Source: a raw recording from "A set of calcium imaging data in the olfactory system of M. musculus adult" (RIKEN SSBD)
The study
The authors use in vivo two-photon GCaMP imaging at several stages of the mouse olfactory system (sensory neuron cell bodies, their axon terminals in glomeruli, and mitral/tufted cells) to compare activity during nasal airflow and during odors at several dilutions.

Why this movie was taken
It is one of many odor trials, here acetophenone 1:100 (inferred from the file label) in a living, tracheotomized mouse with artificial sniffing, one cycle per 0.6 s (inferred). GCaMP3 reports calcium in olfactory bulb mitral/tufted cells, inferred to be dendrites in glomeruli. Both panels show the same 330 x 24 µm strip, 0.66 µm per pixel. Top: gray fluorescence, lightly smoothed. Bottom: blurred dF/F against the mean of 48-53 s; black no change, red to yellow to white increase, blue to cyan decrease. There are 296 frames, 0.095 s apart, each the mean of 3 scans, covering 48.0-75.9 s of an 81 s recording. Exposure lasts 12 s; its onset, about 55 s, is only inferred and was not recorded. No sniff trace, and no motion or bleaching correction.

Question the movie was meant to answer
Does fluorescence in this strip change around the odor exposure or with the sniff cycle, and if so where, when and in which direction?

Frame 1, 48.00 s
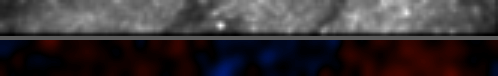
Mitral and tufted cells are resting here between odors, while artificial sniffing probably continues to drive them with air. Each typically sends an apical dendrite into one glomerulus, where the tuft receives glutamate, directly or via external tufted cells, from sensory axons that share one odorant receptor. Periglomerular and short-axon cells restrain this input, so an odor can excite some glomeruli and suppress others. Airflow alone can also drive sensory neurons, partly through their mechanical sensitivity, so calcium may rise and fall with each 0.6 s cycle. Acetophenone will test whether odor adds to, replaces or suppresses that rhythm.

GCaMP3 fluorescence fills three broad territories, each roughly 75-110 µm long and separated by darker gaps, which fits dendritic tufts in three neighbouring glomeruli; a compact bright spot beside one gap may be a cell body or a thick process. Calcium is close to baseline: the middle territory sits slightly below its mean, the brightest one slightly above, and the third is mixed. This difference may reflect glomeruli at different points of the sniff cycle, but one frame cannot separate that from noise or slight movement. Brightness at rest also reflects indicator expression and focus, so it does not rank the glomeruli by activity.

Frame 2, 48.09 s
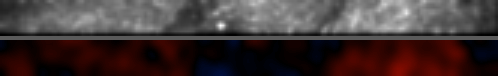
The tufts in the brightest glomerulus probably gain a little calcium over this 95 ms. Their GCaMP3 signal rises above its mean across most of the territory and fades near the territory's margins, as expected if sister mitral and tufted cells are depolarized together. In other work, shared sensory input, glutamate spillover and gap junctions synchronize such cells, and calcium enters their tufts through NMDA receptors and voltage-gated channels.

The first glomerulus also becomes slightly more positive, while the middle one returns toward its mean, leaving a small deficit near the compact bright spot. The three therefore shift in the same direction but reach different levels. This well precedes the inferred odor onset, so an air-driven sniff is a plausible cause. However, a shared upward shift could also come from slight tissue movement or noise; a repeat about every 0.6 s would favor the sniff.

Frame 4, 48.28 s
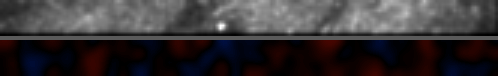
The tufts in the brightest glomerulus lose the small calcium gain of the last note. Their GCaMP3 signal stays above its mean until about 48.19 s, then drops over roughly the next 95 ms to a patchwork around it. The first glomerulus follows the same course, while the middle one becomes only faintly positive before turning mixed.

If airflow caused the rise, sensory input would be waning between sniffs, periglomerular GABA release could be cutting the excitation short, and pumps and exchangers would be clearing calcium. The breakup into small positive and negative patches, however, looks like noise around baseline rather than suppression of particular dendrites. The drop is also abrupt for GCaMP3, whose signal usually decays over a few hundred milliseconds in other work, so slight movement or a shared intensity fluctuation may contribute. A sniff-driven rhythm predicts another rise near 48.7 s.

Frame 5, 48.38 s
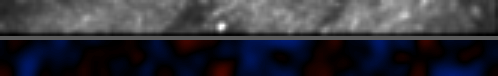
The middle glomerulus's tufts now dip slightly below their mean calcium, with the GCaMP3 deficit spreading across much of the territory. Patches of the brightest glomerulus dip too, while the first stays a weak mixture. The strip is thus drifting lower, about 0.2-0.3 s after the brief rise, which is roughly where the trough of a 0.6 s sniff cycle would fall. If so, sensory axons are probably releasing less glutamate between sniffs, and calcium extrusion is outpacing entry. A level below the mean need not mean active inhibition, because the baseline averages peaks and troughs together.

The compact bright spot turns positive as its surroundings fall. It could be a cell active on its own schedule, but a small, sharp-edged structure is also where slight movement would produce a false change. All these shifts are close to frame-to-frame flicker, so the rhythm remains unproven until a rise recurs near 48.7 s.

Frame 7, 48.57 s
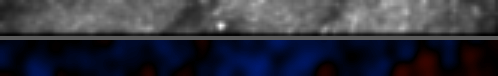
Mitral and tufted cell tufts in all three glomeruli now share a calcium trough, deepest in the middle one. At 48.47 s the GCaMP3 signal falls below its mean across nearly the whole strip, and it stays low in the first and middle glomeruli at 48.57 s. This is more coherent than the earlier patchwork and comes about 0.3-0.4 s after the shared rise, as expected if sensory drive lapses between air sniffs while pumps and exchangers clear calcium. The gap between the first two glomeruli stays closer to its mean, which weakly favors a change in the tufts over a shared intensity drop, though so dim a region is noisy.

Part of the brightest glomerulus, toward its outer margin, is already positive again. That could be an early start to the next sniff response, but patchy noise or movement is equally plausible. The compact spot's gain has gone, so it was probably flicker.

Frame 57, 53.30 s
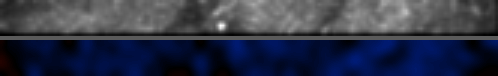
The tufts keep up a calcium cycle that fits the artificial sniff. The rise predicted near 48.7 s does come, at 48.66-48.76 s, although only the brightest glomerulus clearly exceeds its mean. Further rises follow about every 0.6 s, eight or so cycles in all; among the strongest is one at 51.1-51.2 s in the middle and brightest glomeruli. From a low at 52.73 s, GCaMP3 fluorescence rises again in all three by 52.92 s, then falls below its mean almost everywhere by 53.30 s. The early rise near 48.1 s was therefore probably a sniff response, not flicker. Air alone is probably making sensory axons release glutamate each cycle, with calcium clearance between sniffs.

The glomeruli differ. The first follows the rhythm only weakly and has one larger rise of its own near 50.65 s. The middle one usually lags the brightest by somewhat less than 0.1 s; at 53.11 s it is still raised while its neighbours fade from 53.01 s. These differences, bounded by gaps that barely cycle, argue against a shared intensity change and against movement as the main cause. Slower sensory input or stronger early inhibition could delay the middle glomerulus. Acetophenone is not yet expected.

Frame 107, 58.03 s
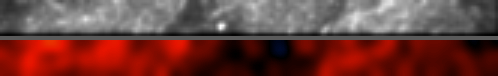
Acetophenone has probably reached the nose and recruited all three glomeruli, the middle one only briefly. GCaMP3 fluorescence climbs across the strip from 55.19-55.28 s. On this first sniff the brightest glomerulus peaks early, at 55.38 s, and falls back; the middle one peaks at 55.47 s, roughly 19% above its pre-odor mean; the first keeps climbing until 55.66 s and hardly falls. Later sniffs lift the outer two to nearly 50% (first, 56.13 s) and 45% (brightest, near 57.2 s), while the middle one's peaks shrink and by 58.03 s it is close to baseline. Sensory neurons of the outer glomeruli probably carry receptors more sensitive to this odor. The middle one may receive weaker or rapidly adapting input, or recruited local inhibition may cut its response short. The gaps brighten too, so out-of-focus dendrites add some signal, but on the first sniff the middle rise follows that glomerulus's own bright processes and exceeds the gap beside it.

The sniff rhythm persists on this raised level. The brightest glomerulus rises by 57.65 s and peaks at 57.74 s; the first peaks about 0.1 s later. Neither returns to baseline, probably because odor drive outlasts each sniff and GCaMP3 decays slowly. The lag suggests slower sensory recruitment or different inhibition in the first glomerulus.

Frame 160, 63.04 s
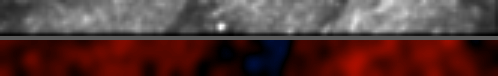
Acetophenone's drive weakens in both outer glomeruli between about 3 and 8 s after its inferred onset. The first glomerulus's sniff peaks fall from nearly 40% above its pre-odor mean near 58.5 s to about 19% at 62.66 s, with its steepest loss at about 59.7-60.6 s. The brightest declines too, from peaks of 28-36% at 58.3-59.7 s to about 20% at 62.56 s. Because both fall together, receptor adaptation in their sensory neurons is a likely cause: in GCaMP2 mice, glomerular habituation after a 30 s odor was traced mainly to the periphery [PMC4585128]. Presynaptic inhibition of the axons or growing local GABA could contribute.

The sniff timing stays distinct. The brightest glomerulus is already raised at 62.47 s and again at 63.04 s, while the first is still low, and over this interval the first lags by nearly 0.1 s. The odor response thus remains sniff-locked.

The middle glomerulus has lost its early odor rise by about 59-60 s, yet it still cycles. Its lows at 62.28 and 62.85-62.94 s lie below the mean, but they are no deeper than its lows in plain air, and its average is close to the pre-odor level. This fits a response that has adapted or been balanced by inhibition; it does not show net suppression.

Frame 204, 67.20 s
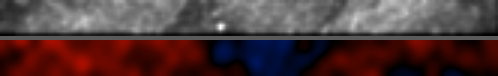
Acetophenone's drive strengthens again in the brightest glomerulus while the first stays weak, up to about 12 s after its inferred onset. The brightest glomerulus's sniff peaks recover from about 16% near 63.8 s to 31-33% at 65.0-66.2 s, and still reach 28% at 66.73-66.82 s. Its earlier decline was therefore reversible, which argues against bleaching and against lasting receptor adaptation as the whole explanation; shifting inhibition or a changing odor supply could be involved. The first glomerulus peaks at only about 12-19% and again lags, by roughly 0.1 s; it remains above its mean through 67.20 s.

The middle glomerulus shows a modest rise around 63.1-65.0 s, with peaks of 10-15%, then returns to cycling around its pre-odor mean. It climbs slightly above that mean at 66.73-66.82 s, with its neighbours' peaks, and falls broadly below it by 67.10-67.20 s. This is almost the swing it showed in plain air, so air-driven input probably accounts for most of it, with no sign of suppression.

The brightest glomerulus is unusually low at 67.20 s, in patches below its mean, when its next rise is roughly due. Odor drive may be ending, near the inferred offset, but the next sniff could be just tens of milliseconds away.

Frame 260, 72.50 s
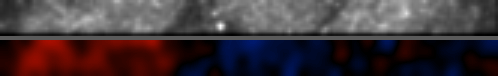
The end of acetophenone separates the three glomeruli, each of which leaves the odor in its own way. The brightest loses its drive within about one sniff: no new peak comes near 67.4 s, and GCaMP3 fluorescence is at or below its mean by 67.58 s. Its tufts then cycle weakly around that level, dip to about -8% near 68.9 s and recover, reaching 14% at 72.21 s.

The first glomerulus instead gains calcium after its neighbour has collapsed. Its tufts climb to about 27% at 68.14 s, their highest since about 59.7 s, then settle over several seconds, dropping close to their mean at 71.36 and 71.93 s before another peak at 72.31 s. Because the rise begins as odor drive appears to stop, release from inhibition or an offset response is a plausible cause; odorant lingering on high-affinity receptors could explain the slow tail but not easily the increase.

The middle glomerulus sinks as the odor ends. From about 67.6 to 71 s it averages 3-5% below its pre-odor mean, reaching about -9% between sniffs and only baseline at its peaks. Persisting inhibition, depleted transmitter or an after-hyperpolarization could lower both it and the brightest one; slow drift alone would not explain why the dip starts at offset and eases by about 72 s. The sniff rhythm continues in all three, probably driven by air.

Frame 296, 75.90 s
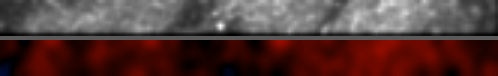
The tufts in all three glomeruli return to an air-driven rhythm, about 9 s after acetophenone's inferred offset. The first glomerulus has one more large rise, about 21% at 72.78 s, then settles to cycles averaging about 7% above its pre-odor mean and sinking almost to that mean between sniffs. Its lingering drive has thus largely faded, probably as odorant clears and transmitter release and calcium settle.

The brightest glomerulus becomes stronger with air than it was before the odor. Its sniff peaks grow to 14-17%, compared with 9% or less earlier. After a trough at 75.52 s it peaks at 75.81 s, about six 0.6 s cycles after its peak near 72.2 s. Recovered or sensitized sensory input, weaker inhibition or residual odor could explain this; upward drift is possible.

The middle glomerulus is back in its pre-odor range from about 72.7 s, with peaks of 5-7% in several cycles and lows of about -5 to -8%. It rises last and is still climbing at 75.90 s, when its neighbours have begun to fade, matching its pre-odor lag. Its reversal argues against bleaching as the cause of the dip after the odor, and fits fading inhibition or recovering input instead.

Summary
Mitral and tufted cell tufts in three presumed glomeruli carry a calcium rhythm probably set by artificial sniffing. Each sniff drives glutamate release from sensory axons, and clearance and local inhibition lower calcium between sniffs. Before odor, GCaMP3 fluorescence cycles about every 0.6 s around its mean, most clearly in the middle and brightest glomeruli.

Acetophenone's probable drive arrives at about 55.2-55.3 s in all three. The first glomerulus peaks near 50% above its pre-odor mean (56.1 s) and the brightest near 45% (57.2 s). The middle one rises to about 19% on the first sniff, then returns to its pre-odor level by about 59-60 s. Both outer responses fall by about half by 62.7 s; the brightest recovers to about 33% by 66.2 s. At about 67.2-67.6 s the brightest collapses, while the first rises again to 27% at 68.14 s and the middle dips below its pre-odor mean until about 72 s. By 75.90 s all three follow the sniff again.

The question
Yes, though neither odor nor sniff timing was recorded. Fluorescence increases in all three glomeruli at about 55.2 s, lastingly in the outer two and transiently in the middle. The raised period of about 12 s in the brightest matches the exposure. During odor the middle glomerulus does not fall below its usual sniff cycle; a clear decrease, averaging 3-5%, comes only after offset and later reverses. A 0.60 s rhythm runs throughout. Sideways movement is well under a micrometre, and glomeruli differ in phase while the gap between the first two hardly cycles, so movement is unlikely to cause most of it; movement in depth cannot be excluded. Light from out-of-focus dendrites, seen as brightening of the gaps, inflates some odor values.

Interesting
1. Glomeruli keep different sniff timing, and odor changes it. During odor the first lags the brightest by about 0.1 s; the middle lags by about 65 ms in air but less than 40 ms with odor. Three repeat trials at this site show the same odor-period lag of the first, and broadly the same shortening of the middle's. Diverse timing across output cells is known under artificial inhalation [PMC6597857]. Confidence is high for the first, moderate for the middle; recording airflow and imaging axon terminals would separate sensory from inhibitory delays.

2. Odor deepens the rhythm selectively: early in the odor the cycle roughly doubles in the first and brightest glomeruli, but is unchanged in the middle, whose mean also rises. Sniffing may gate odor-driven glutamate release. Confidence is moderate to high; compare dilutions and continuous airflow.

3. The glomeruli stop differently. The brightest falls within about one sniff, the first rises after offset, and the middle undershoots. The undershoot recurs in all three repeats and a clear rise of the first in two; in the third it holds its level. Confidence is moderate to high that they differ, low on cause: release from inhibition, lingering odorant or adapted input remain open. Imaging axon terminals and blocking GABA receptors would test it.

